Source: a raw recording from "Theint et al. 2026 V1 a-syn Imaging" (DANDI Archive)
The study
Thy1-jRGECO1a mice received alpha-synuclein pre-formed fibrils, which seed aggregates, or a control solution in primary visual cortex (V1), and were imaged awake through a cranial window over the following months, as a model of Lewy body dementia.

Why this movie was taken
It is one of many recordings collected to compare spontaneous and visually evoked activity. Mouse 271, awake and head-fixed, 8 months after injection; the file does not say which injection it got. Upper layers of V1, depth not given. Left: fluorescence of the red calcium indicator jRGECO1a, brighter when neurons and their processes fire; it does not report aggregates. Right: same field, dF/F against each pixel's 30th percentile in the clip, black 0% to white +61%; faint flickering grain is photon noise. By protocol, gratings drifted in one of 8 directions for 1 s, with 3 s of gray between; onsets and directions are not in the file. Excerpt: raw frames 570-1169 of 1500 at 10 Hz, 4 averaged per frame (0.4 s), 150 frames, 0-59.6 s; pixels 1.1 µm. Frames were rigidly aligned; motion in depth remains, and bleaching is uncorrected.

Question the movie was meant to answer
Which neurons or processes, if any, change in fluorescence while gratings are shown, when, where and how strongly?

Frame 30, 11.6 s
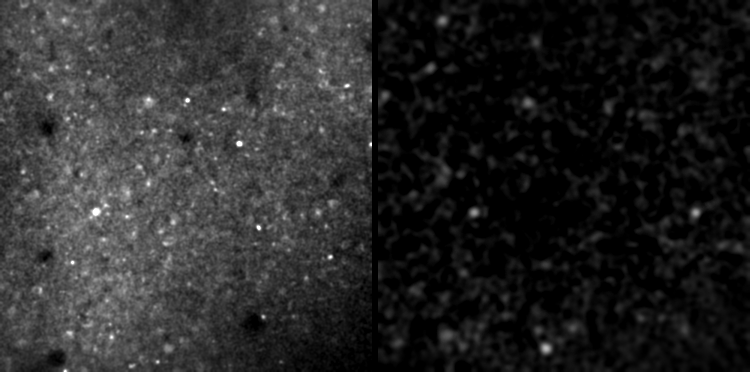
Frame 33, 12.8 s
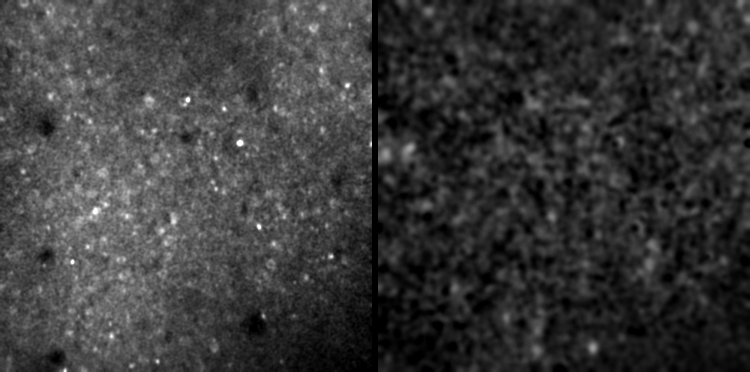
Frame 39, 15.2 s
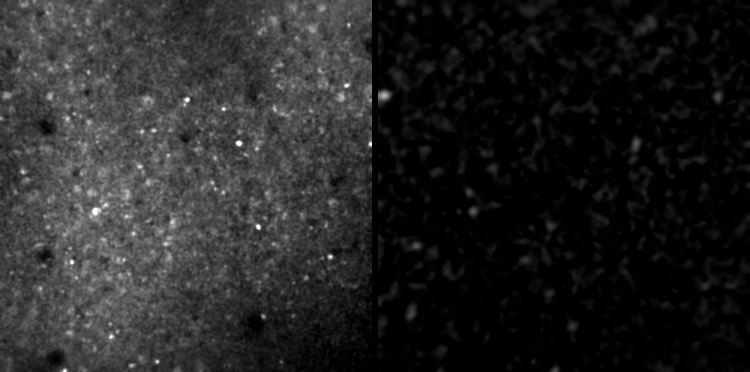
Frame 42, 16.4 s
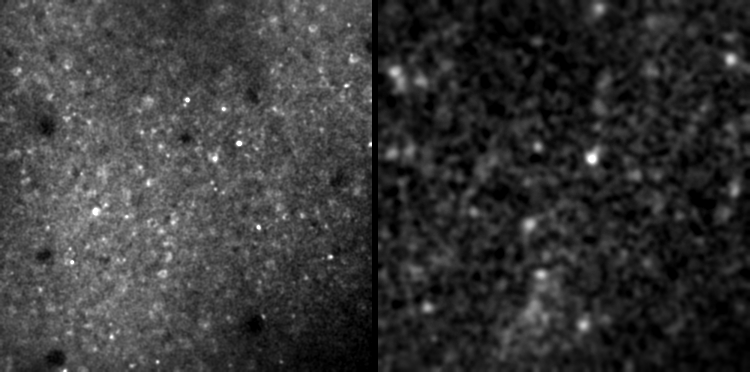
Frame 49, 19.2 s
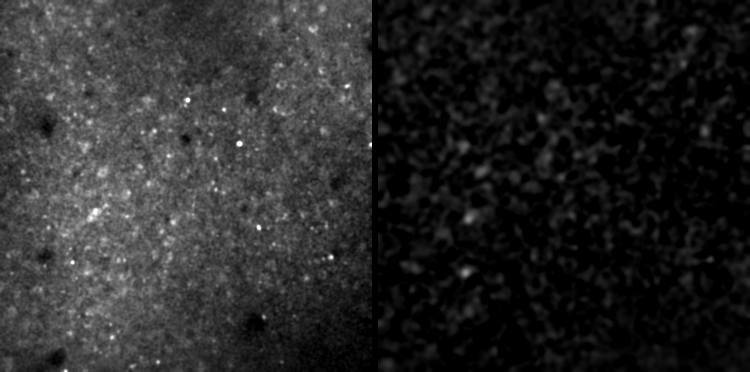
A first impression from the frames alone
One structure fires late in the 4 s cycle, at times that repeat every 16 s (every fourth grating). Seen: this structure is raised at 11.2-11.6, 23.6, 27.2-27.6, 39.6, 43.6 and 59.6 s. The set 11.6, 27.6, 43.6, 59.6 s is evenly spaced by 16 s and fills every such slot from its first event to the clip end; 23.6 and 39.6 s form a second 16 s pair one cycle earlier. Exceptions are 25.6, 47.2 (weak) and 49.2-49.6 s, and the second set is missing at 7.6 and 55.6 s. The summary says it skips most cycles; a 16 s rule would say which ones. Inference: if the 8 directions were shown in a fixed 45-degree order, four gratings later is the opposite direction of the same axis, so 16 s recurrence is what an orientation-selective neuron would give, with the adjacent slot as a flanking orientation. The grating order is not in the file and the pattern was found after looking, so chance or a slow intrinsic rhythm remain possible. The firing also falls when the neuropil is low, about 0.8 s before the trough, which would suit a late or offset response better than the general drive.

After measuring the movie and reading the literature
Cell follows the 4 s grating clock
One small structure in mouse visual cortex brightens at the same moment of the 4-second grating cycle in 11 of 15 cycles, whereas the claimed "every fourth grating" rhythm is not distinguishable from chance in this one-minute clip.

Two tests this claim needs cannot be run: the stimulus log and the unused raw frames are not supplied. The tests that could be run, of 16 s recurrence in this site and across the field, did not support it.

A small bright body on the right of this visual-cortex field really flashes when the reader says. Its largest rises are 57-78% above its surround against noise of 7%. It is visible in the fluorescence panel, and lateral shift is under a third of a pixel. A calcium event in a cell or process is the likely cause.

The clear rhythm is 4 s. Of 14 peaks, 11 fall 3.2-3.6 s after a multiple of 4 s, in 11 of 15 cycles. Four weaker ones, at 3.2, 31.2, 35.6 and 51.6 s, were not listed by the reader. Locking is strong (p=0.0002), sharpest at 4.0 s, and survives correction over 178 sites. Three peaks are off-phase, four cycles lack one, and the nine cycles the reader did not name reach only p=0.058.

With 4 s phase kept and cycles shuffled, every fourth cycle is not favoured: lag-4 p=0.18, contrast p=0.27; lag 3 is higher. A 'complete' every-fourth set arises in 18% of shuffles with six cycles chosen. Two adjacent slots give p=0.059. With only 15 cycles these tests are weak, detecting a 1 SD rule 14% and a 2 SD rule 59% of the time. A fixed direction order should also bring other cells back at 16 or 32 s; locked sites do not return (p=0.69, 0.12), though a 0.6 SD effect would be missed. So the rule is unproven rather than disproved.

The locking looks visual at field level: 44/178 sites here, 10/134 and 11/56 in two other mice, 3/53 in a third, and 0/124 and 1/204 in black-screen clips. Those clips show other sessions, so a visual cause for this site is inferred. Processing did not create the rhythm, as the same pipeline gives none without gratings. The field's late-phase majority (24/44) is partly made by neuropil subtraction: it falls to 12 of 44 in raw traces, and 12/178 background patches also lock. The target itself keeps its phase.

'Late' refers to an arbitrary clip start; on the recording clock the phase is 0.75 s. Onset, offset and pre-stimulus responses cannot be separated.

The source paper was not readable. Grating-locked, tuned V1 responses in Thy1-jRGECO1a mice are published (PMC6181368), and nothing of substance is left as new.

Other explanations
Missing decisive tests, first: alignment to the stimulus log and the held-out raw frames; neither is supplied.
1. Orientation tuning with a fixed 45-degree order giving 16 s recurrence (about 10%). For: all reader-named slots are real events; adjacent-pair p=0.059. Against: no lag-4 or every-4th excess; no shared lag-4 (p=0.69) or lag-8 (p=0.12) recurrence among locked sites, and 0% with individual period-4 or period-8 tuning at p<.05. Limit: the field test finds an injected 1.0 SD signal but misses 0.6 SD (p=0.10), and the single-site test is weaker. It also assumes other sites are tuned.
2. Tuned response, randomized order (about 35%, compatible with the best explanation): would explain variable size; not testable here.
3. Offset or pre-stimulus ramp-up response (about 25% as the type of lock, also compatible): peaks 0.4-0.8 s after the neuropil peak and 0.8-1.2 s before its trough. Not separable from an onset response.
4. Artefact of motion, depth or processing (about 3%). Lateral shift at most 0.3 px; the ring does not follow; the nearest active neighbour (333, 202) is uncorrelated or opposed overall (r=-0.24), although it is raised together with the site at 3.2, 11.2, 31.2 and 39.6 s. Depth motion is not wholly excluded.
5. Intrinsic rhythm or chance agreement with 4 s (about 5%). Locking is sharpest at 3.95-4.05 s and absent from black-screen clips, but those are other sessions and probably other cells.

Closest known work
Nearest: PMC6181368 (opened, passages). Thy1-jRGECO1a mice, V1, two-photon, gratings in 8 directions; cells give tuned, stimulus-locked responses and single trials are shown. Same: mouse line type, indicator, area, stimulus. Differs: anesthetized, known onsets, no a-synuclein study. Left as new: nothing of substance beyond one more locked site.
PMC13496207 (opened, passages): awake mice, repeated audiovisual stimuli; visual neurons divide into stimulus-activated and stimulus-inhibited ramp-up classes (44% ramp-up in visual cortex). Same: cells with different phases in a repeated stimulus. Differs: known times, other stimulus.
PMC4537103 (opened, passages): a grating flash evokes early and long-delayed V1 activity. Differs: flash, known timing.
PMC10849505 (not opened, search result): learned stimulus timing in mouse V1.
PMC7092962 (opened, no match for searched terms): about half of mouse V1 neurons respond to gratings (abstract).

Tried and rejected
Periods 2.4-20 s: sharp maximum at 4.0 s; a broad 12-16 s hump (0.36-0.40) has no peak at 16 s. Every 2nd, 3rd, 4th, 5th, 8th contrasts: none significant. Field-wide pattern similarity at lags 1-12: in grating movies only lag 1 (adjacent cycles) is repeatedly raised; main-movie lags 8 (p=.07) and 10 (p=.056) and a few lag 3, 4 and 8 values near .01-.05 in other mice do not agree and are uncorrected. Neuropil subtraction as the cause of the target's locking: rejected; as a cause of how many sites appear 'late': partly true. Averaging and excerpting: 4-frame averaging gives exactly 10 bins per 4 s and the same pipeline gives no 4 s locking in two black-screen clips, so processing did not create the 4 s rhythm. Excerpting can have helped create the 16 s rule: only 15 of about 37 cycles are seen, one member is the final frame. The reader's held-out frames (46, 206, 366, 526, 1326, 1486) are not supplied.
Corrected from my first draft: the site's phase class is 24/44 (clip clock) or 23/42 (recording clock), and the nearest neighbour does share some events.

